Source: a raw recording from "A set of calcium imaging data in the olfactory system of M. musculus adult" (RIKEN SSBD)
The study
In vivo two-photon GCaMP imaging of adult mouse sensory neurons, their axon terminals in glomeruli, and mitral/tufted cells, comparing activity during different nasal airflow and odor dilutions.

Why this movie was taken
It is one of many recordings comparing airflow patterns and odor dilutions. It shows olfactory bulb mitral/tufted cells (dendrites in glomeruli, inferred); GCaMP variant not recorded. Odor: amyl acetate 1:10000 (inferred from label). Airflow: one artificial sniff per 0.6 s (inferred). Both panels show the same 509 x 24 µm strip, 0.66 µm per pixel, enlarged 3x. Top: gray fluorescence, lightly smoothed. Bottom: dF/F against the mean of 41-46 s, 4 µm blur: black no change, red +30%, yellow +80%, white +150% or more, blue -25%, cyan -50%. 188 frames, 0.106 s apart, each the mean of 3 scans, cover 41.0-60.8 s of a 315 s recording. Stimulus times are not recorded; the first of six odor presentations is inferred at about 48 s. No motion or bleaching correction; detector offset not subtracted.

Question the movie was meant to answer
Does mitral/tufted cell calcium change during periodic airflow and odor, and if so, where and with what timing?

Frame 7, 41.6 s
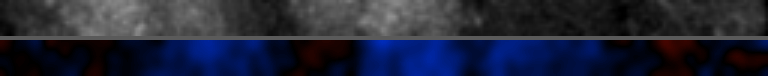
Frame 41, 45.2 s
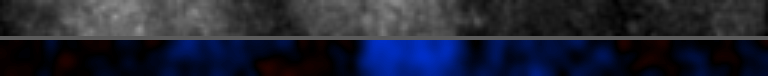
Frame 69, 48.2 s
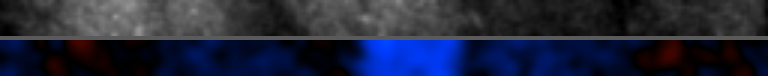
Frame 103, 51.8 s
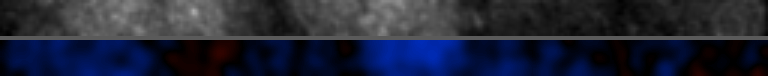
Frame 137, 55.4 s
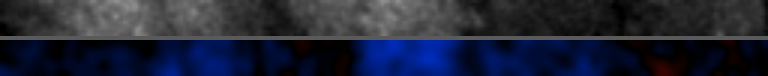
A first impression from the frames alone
The outer glomerulus starts its odor rise while mid-strip is still in its trough, although its faint baseline rhythm trails mid-strip. At 48.8 s the outer tufts are already clearly elevated while mid-strip is at a deep trough. At 49.5 s they are again strongly elevated while mid-strip is still below its mean, although part of that second value is leftover from the first peak. In baseline, the notes place the faint outer rhythm about 0.2 s after mid-strip. The same glomerulus may therefore shift to an earlier sniff phase when odor drives it. Odor concentration is known to advance sniff phase in mitral and tufted cells, but leading a strongly airflow-driven neighbor would be notable. A steep, large transient also crosses any threshold earlier, and the odor valve need not be locked to the sniff.

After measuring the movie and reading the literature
Odor reverses a glomerulus's faint airflow rhythm
In 28 of 28 clean-air puffs one spot in the mouse smell center dimmed slightly while its neighbor brightened, but in both odor puffs the two brightened together; whether the odor-driven spot truly starts first could not be established.

The decisive tests of a lead could not be run: valve and pump times, unaveraged scans and the five later odor presentations are missing. Everything below is one glomerulus pair, one presentation and two odor sniffs.

The first reader saw the outer glomerulus rise with odor while mid-strip, which pulses with every air puff, was in its trough, although in clean air the outer rhythm seemed to trail. The picture is correct: at 48.84 s (frame 75) outer is up 37% and mid-strip is at its minimum, -26%. The clean-air rhythm is real: 4.2%, 0.195 s after mid-strip, and not measurable before odor under continuous air.

The firmest result is a change of relation. While mid-strip rises, outer falls in 28 of 28 clean-air cycles; in 2 of 2 odor sniffs both rise. Mid-strip itself does not shift. The lag is about a third of a cycle, so this is not exact antiphase. I infer, without a test, that a faint airflow-linked suppression is overridden by odor excitation. A far-right area without an evident odor response falls too, in 25 of 28 cycles; removing it by regression leaves the outer rhythm, but an optical or axial-motion source is not excluded.

The lead is unsettled. Using the unsaturated outer edge, half-rise in the first sniff is 48.912 against 48.928 s, with the same peak frame, and 7-10 ms apart after correcting for calcium decay. A shared start would lift mid-strip by only about 4% at frame 75, below its 6.4% noise. Against a tie: the second sniff has a 56-59 ms lead, the raw 10% crossing in the first leads by 69 ms, and mid-strip at frame 75 is 1.9 sd below a same-waveform prediction. A simulation with equal onsets, scan averaging and noise gives -2 +/- 13 ms, so averaging explains the first sniff but not the second. Natural scatter between airflow-driven regions, 35-51 ms, could.

Saturation of the outer center also exaggerates its lead; sideways motion and repeated frames do not explain it. Odor supply timing remains a live rival: under continuous air the same region gives two odor peaks about 0.68 s apart without a pump rhythm.

The nearest paper I opened, PMC7378796, reports odor phase advance in mitral cells against baseline inhibition; PMC6597857 reports clean-air suppression in some mitral and tufted cells. The record has no paper text, and the likely source, Iwata and colleagues 2017, is known only through reference lists. What is left is one example of a known kind.

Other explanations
(a) True earlier sniff phase than the airflow-driven neighbor. FOR: sniff 2 lead 56-59 ms, beyond the simulated noise; early foot in sniff 1. AGAINST: sniff 1 decay-corrected lead only 7-10 ms; natural scatter 35-51 ms; 2 sniffs. Needed and unavailable: valve and pump times, more presentations. About 15%.
(b) Outer onset follows the odor valve or a pulsed odor supply, not the sniff. FOR: with continuous air and no pump rhythm the same region still gives two peaks about 0.68 s apart; periodic odor onsets are about 0.57 s apart after decay correction, near but not exactly the pump period. AGAINST: both periodic onsets fall near mid's rise. About 15%.
(c) Saturation, 3-scan averaging or excerpting makes the lead. Saturation biases the full outer region early (48.895 against 48.912 s). Averaging plus noise gives no mean bias (-2 ms, sd 13 ms), enough for sniff 1, not for sniff 2. Axial motion not testable. About 5%.
(d) The clean-air outer rhythm is neuropil, hemodynamic or axial motion. FOR: far-right area shares the phase. AGAINST: regressing out that area and left_mid leaves it at 4.8% (se 0.4), and its absolute amplitude is 0.0159 against 0.0027 in the far area, though the far trace is noisy and a multiplicative artefact would scale with brightness. About 5% as full account, but not excluded.

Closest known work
Nearest opened: PMC7378796. Putative mitral cells advance odor spikes in a graded way (206.7 ms against 268.6 ms at baseline), some precede tufted cells, and baseline inhibition can be overcome by odor excitation. Same: odor changes sniff phase against baseline inhibition. Differs: single cells in freely breathing animals, not two glomeruli under artificial sniffing.
PMC6597857 (opened passages): artificial inhalation with GCaMP; diverse onset latencies in one preparation; clean-air inhalation gives phasic suppression in some mitral and tufted cells. Differs: 0.25 Hz; the passages read do not compare clean-air suppression with odor phase in the same glomerulus.
PMC8059884 (opened passages): glomeruli activated by one odor respond at different latencies; occasional inhalation-linked decreases attributed to clean air. Differs: glutamate sensor.
PMC7873094 (opened passages): nothing on this.
PMC3027679, PMC6306510, PMC12236928: search openings only, not opened.
Iwata 2017: not found in the search; not opened.
Left as new: only this one example pair showing fall-to-rise reversal beside an airflow-driven neighbor.

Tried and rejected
Inverting the dF/F colours for timing: clips at +150%, and the script stopped with an error after the first window; replaced by the linearised gray panel and unsaturated outer edge. Raw half-rise of outer in sniff 2: undefined on the falling tail. Mid half-rise in the continuous movie: too noisy (sd 0.076 s for the first peak). Sideways motion and repeated frames: rejected. Harmonic subtraction of mid: residual sd 0.064 hides a 17% foot. Regressing out far and left_mid did not remove the outer rhythm. Same-onset simulation does not explain sniff 2 by noise alone. Detector offset, fixed display contrast and gamma mean absolute amplitudes are not calibrated.

